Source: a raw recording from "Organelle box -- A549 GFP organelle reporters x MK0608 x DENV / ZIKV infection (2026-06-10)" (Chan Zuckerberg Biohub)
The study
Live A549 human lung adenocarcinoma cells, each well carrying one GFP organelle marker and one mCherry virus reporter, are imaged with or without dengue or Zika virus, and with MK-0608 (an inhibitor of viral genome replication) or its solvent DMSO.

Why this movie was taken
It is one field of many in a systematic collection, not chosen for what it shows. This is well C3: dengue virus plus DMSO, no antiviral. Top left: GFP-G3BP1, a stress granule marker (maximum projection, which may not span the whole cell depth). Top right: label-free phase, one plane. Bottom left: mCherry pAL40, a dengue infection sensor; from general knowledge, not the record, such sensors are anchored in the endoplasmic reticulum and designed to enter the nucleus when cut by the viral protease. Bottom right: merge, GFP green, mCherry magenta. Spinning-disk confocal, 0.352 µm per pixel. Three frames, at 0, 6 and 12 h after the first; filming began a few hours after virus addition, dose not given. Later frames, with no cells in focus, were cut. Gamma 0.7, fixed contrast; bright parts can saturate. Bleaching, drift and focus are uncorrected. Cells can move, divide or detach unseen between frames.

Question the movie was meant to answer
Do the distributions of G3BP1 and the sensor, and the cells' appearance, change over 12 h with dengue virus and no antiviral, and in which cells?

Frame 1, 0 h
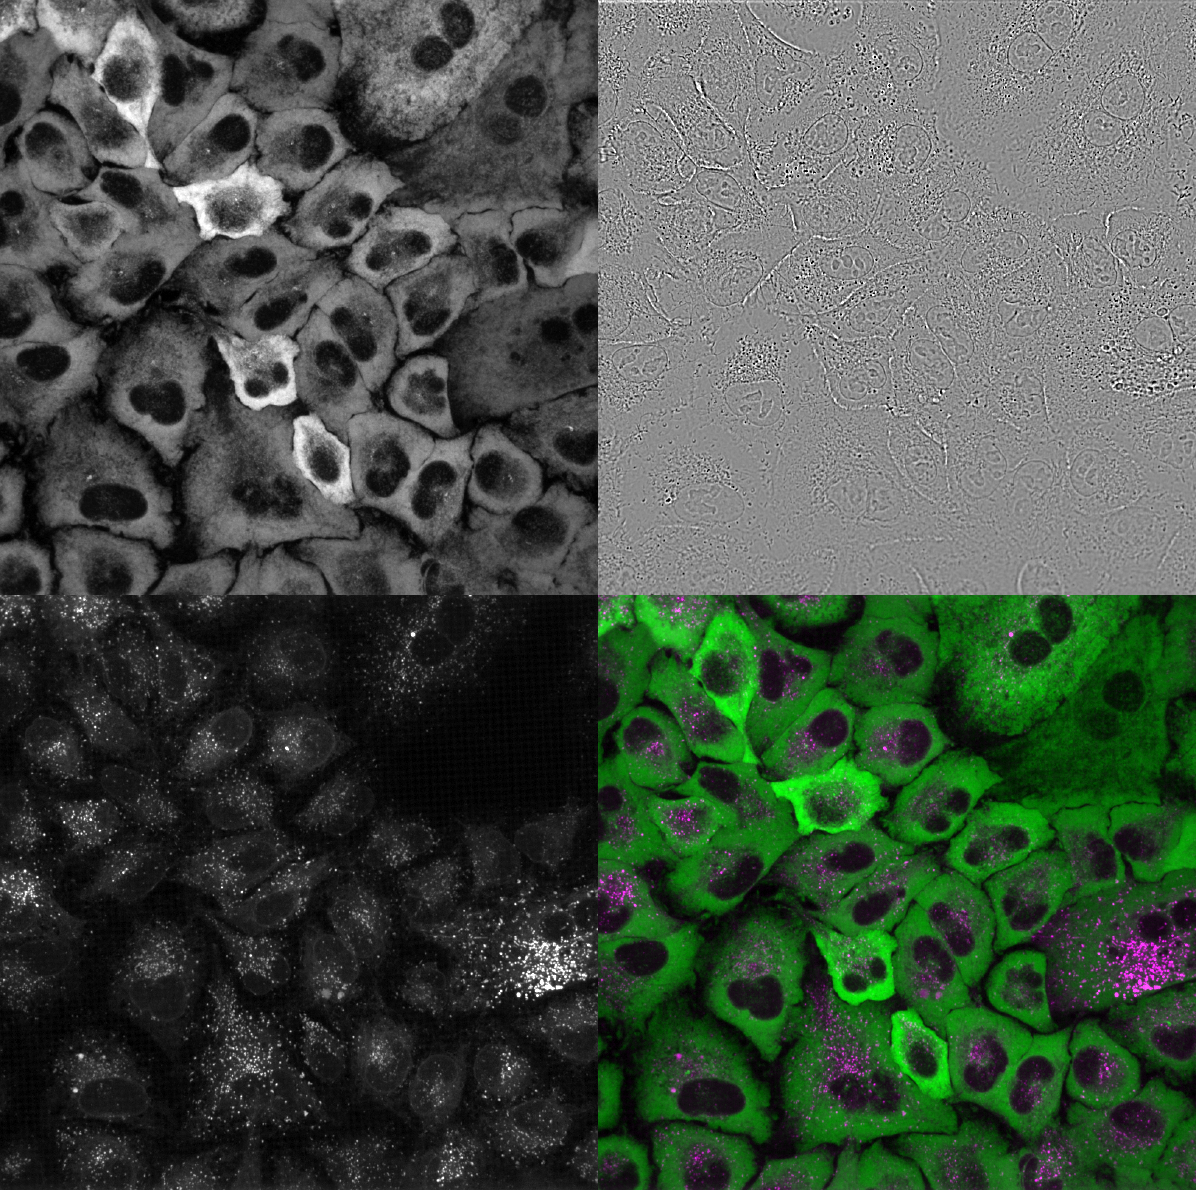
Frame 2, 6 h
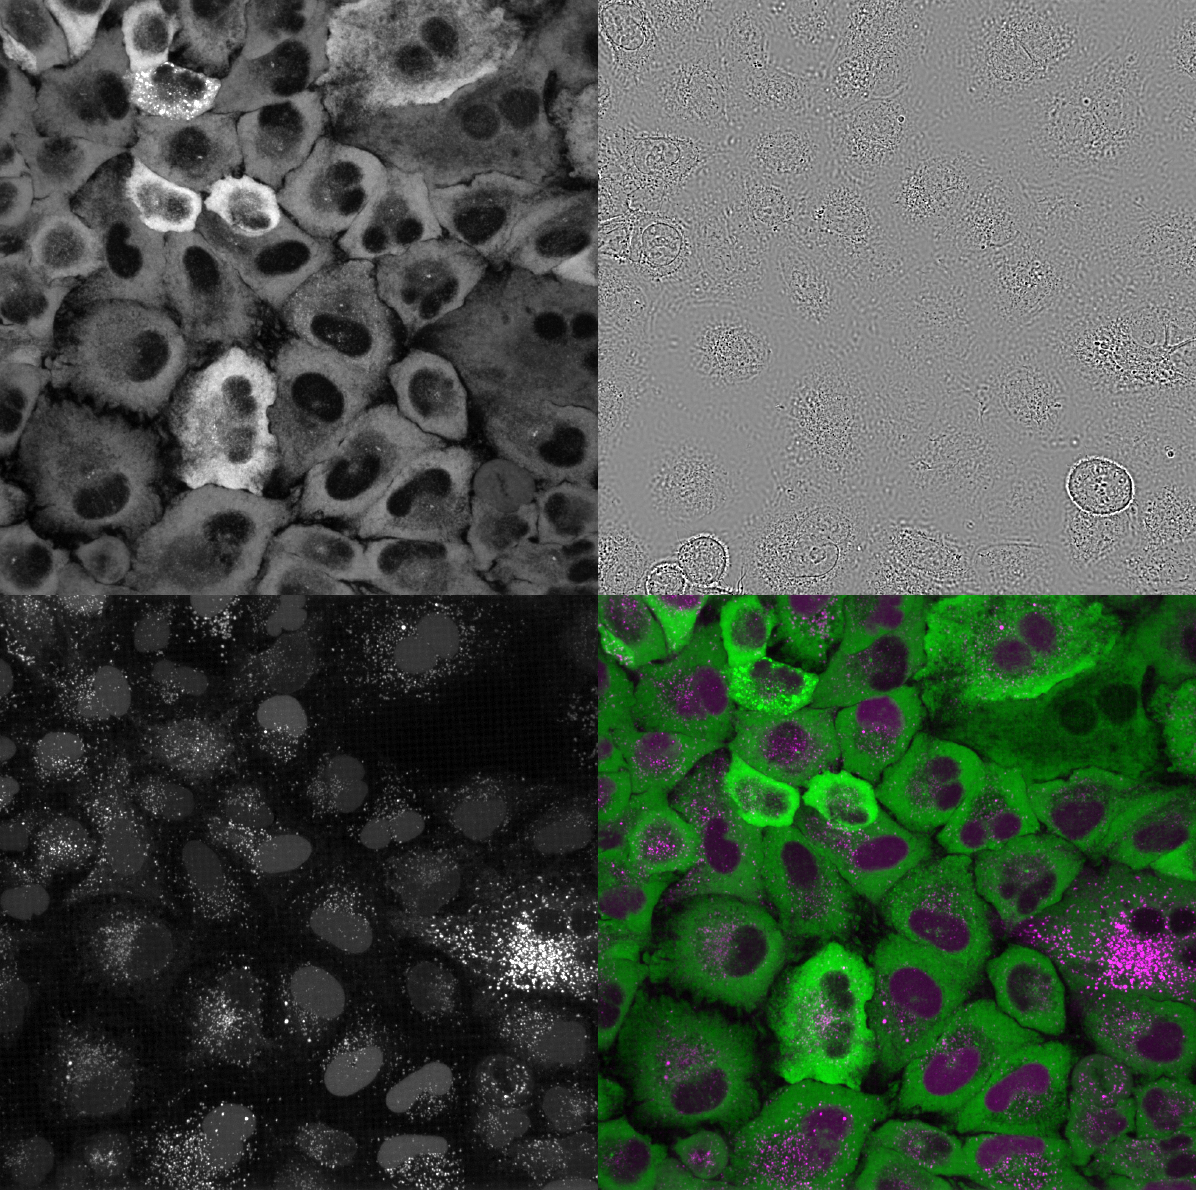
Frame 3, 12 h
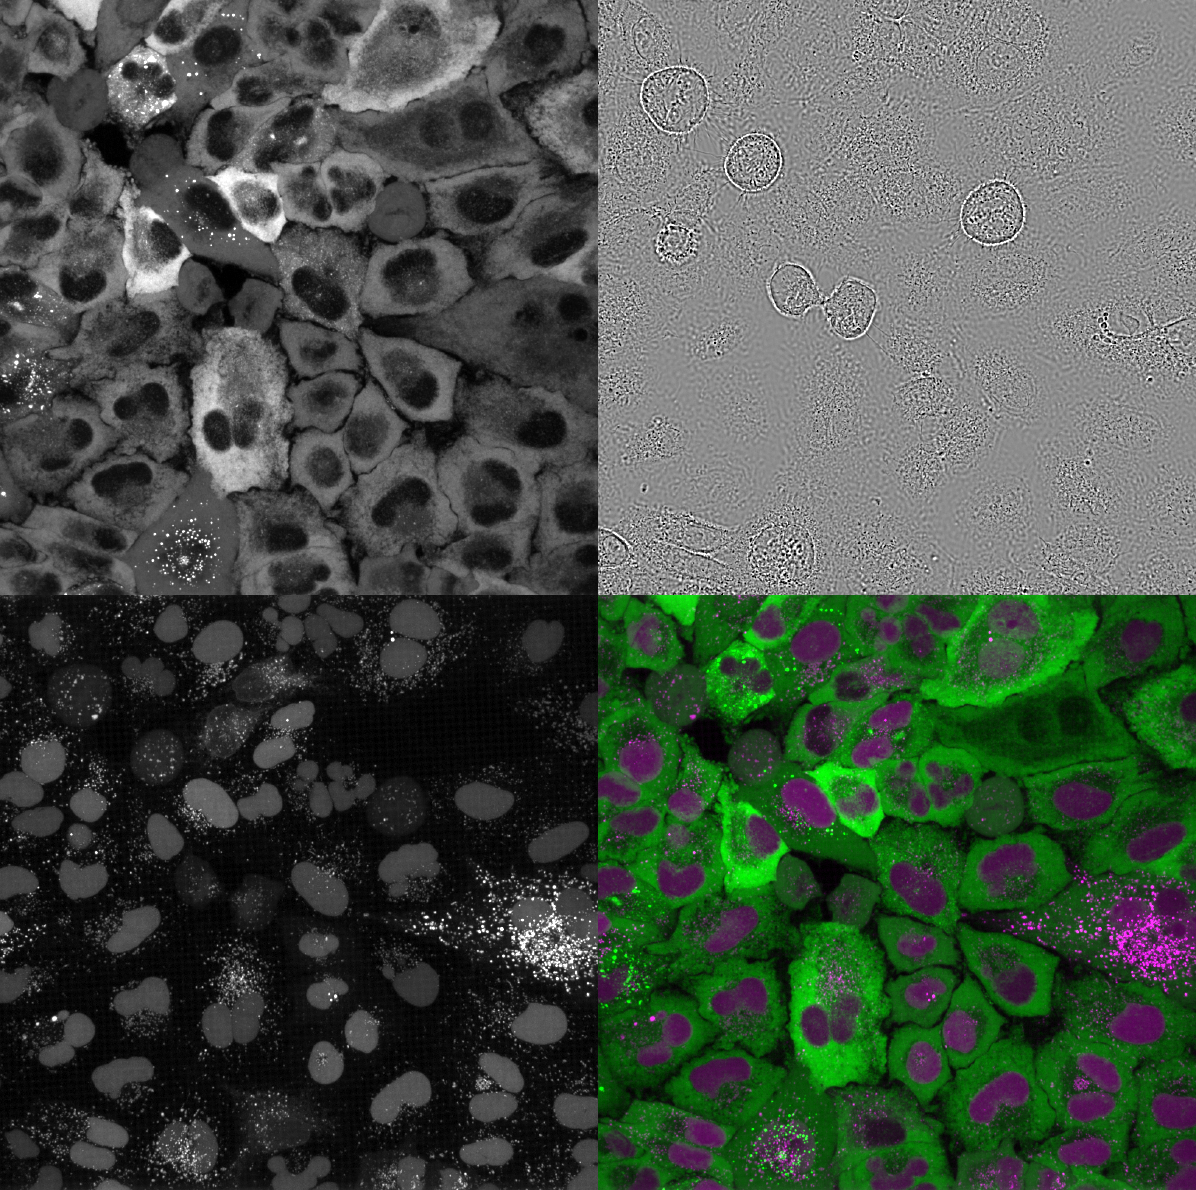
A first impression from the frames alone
Granule-bearing cells lose the fine texture of cytoplasmic G3BP1 and come to resemble mitotic cells. Seen: outside their foci, these cells show an even, fairly dim G3BP1 background with hardly any fine texture, while nearby sensor-positive cells stay mottled right up to their edges. Rounded, probably mitotic cells share this smooth, dim look. Known: polysomes and organelles help pattern a translation factor's cytoplasmic distribution, stress granules form when initiation stalls, and translation also falls in mitosis. Inference: the smooth background may report a cell-wide loss of polysome- or ER-associated G3BP1, so these cells have switched state completely. It might also mean that they recently left mitosis or had their organelles rearranged by virus. Smoothness might even precede foci and could predict them.

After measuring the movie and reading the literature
Smooth, featureless cytoplasm in two granule-bearing infected cells
In a dengue-infected culture, two cells that gather a stress-granule protein into droplets show that protein unusually evenly in the rest of the cell, but many other droplet-bearing cells do not, and the cause is untested.

What the claim needs, and lacks: no z-stack, RNA, translation, ER or RNase L readout exists here, the cells were chosen by eye, and the frames are 6 h apart. The one comparison of all cells by focus number, imperfectly outlined, found no overall difference (37 vs 83 cells, p=0.30). The finding is therefore about some cells, not about granule-bearing cells.

What is seen: in the 12 h frame, the two named cells have an even G3BP1 background between their foci. Of three smooth-looking granule cells, two lie below all 14 granule-free neighbours and all five rounded, dividing-looking cells in texture; a check indicates that these two are the named ones. They are not dimmer than neighbours, so 'dim' fails. The likeness to dividing cells is in texture; in the main frame those cells are dimmer.

How far it goes: in four frames, 6 of 12 eye-chosen smooth granule-cell observations lie below every sampled neighbour of their frame; the pooled medians differ (0.071 vs 0.100), but 33 of 44 intensity-matched neighbours are smoother than the roughest of the twelve, and one frame shows no difference. Granule cells that I had classed as mottled are not cleanly separate: one is smoother than all six of its neighbours, and 7 of 15 could not be measured. Smooth granule cells are visible in all three other dengue fields of this well. In one uninfected and one drug-treated field I saw none with many dispersed foci, but smooth cells without foci occur there.

Could the image processing make it? Yes, in part. A maximum projection flattens thick cells, and the lower named cell looks tall. The upper cell, with its dark nucleus and no sharp phase outline, does not. Puncta too faint to be masked also count as texture, so part of the contrast with fine-puncta cells may be made by the measure.

Cause is untested. A cell-wide RNA-granule state is my slight preference (about 35%), over projection geometry (30%) and organelle rearrangement (20%). The nearest opened paper, PMC7008361, shows RNase L activation in A549 forming small spherical G3BP1 bodies with mRNA loss; but granule size and shape did not separate my classes. Recent mitosis is unlikely for one pair that seems smooth in two frames 6 h apart, matched only by position. I found no description of the smooth background in the passages I read, after limited searching. It is a modest lead, best tested with a z-stack and an mRNA stain.

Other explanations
Geometry and projection (about 30%): a thick, evenly filled cell gives a flat maximum projection; the lower named cell shows a nucleus sharp in the phase plane of the tall rounded cells and a partly filled nuclear area in GFP. The upper named cell argues against (dark nucleus, no sharp phase outline), but one cell is not a test. ER or organelle rearrangement by virus (about 20%): no ER marker, not testable. Selection, masking or compression (about 10%): I picked the cells by look, and puncta below the focus threshold count as texture, which makes fine-puncta cells look mottled; intensity matching addresses brightness only. Recent mitosis (<5%): texture does not separate smooth from rounded cells, but a pair in C3_6 seems smooth at both f3 and f4, matched by position only. Smoothness preceding foci: not testable at 6 h spacing; smooth granule-free cells exist without infection and with drug.

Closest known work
Nearest, opened (passages only): PMC7008361, RNase L activation in A549 by poly(I:C) gives small spherical G3BP1 bodies and blocks stress granules; same cells and protein, but no dengue, and no background texture in the passages read. PMC8177694 (opened, opening passages): DENV-2 in A549, RNase L mRNA decay by smFISH; no G3BP1 background seen. PMC10312499 (opened, passages): polysome collapse with G3BP-dependent granules raises particle mobility in U2OS; cell-wide, but not a G3BP1 pattern. PMC10653888 (opened, passages): DENV4 in A549, PKR-dependent p-eIF2a. PMC5225315 (opened, passages): DENV represses host translation but suppresses arsenite granules in Huh7. PMC11234502, PMC13426940 (abstracts only). Left as possibly new: only the even G3BP1 background in some granule-bearing cells.

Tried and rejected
Texture map dominated by edges and foci. Patches without focus masking contaminated by granules; even so, clean patches in the two named cells gave 0.044-0.056. Automatic cells: null overall, leaky outlines, kept as evidence against. Hand points: 12 of 88 cell observations dropped for too few clean windows, namely 3 of 15 smooth, 7 of 15 mottled granule cells and 2 of 50 neighbours; my first draft said 13. The pooled 'mitotic' group of 6 in a check includes one dim interphase pair from the drug field, so I now cite only the five rounded cells of the main movie; no pooled smooth-vs-mitotic p value is used. Granule size and shape did not separate the classes. C3_6 frame 1 largely dark, not used.

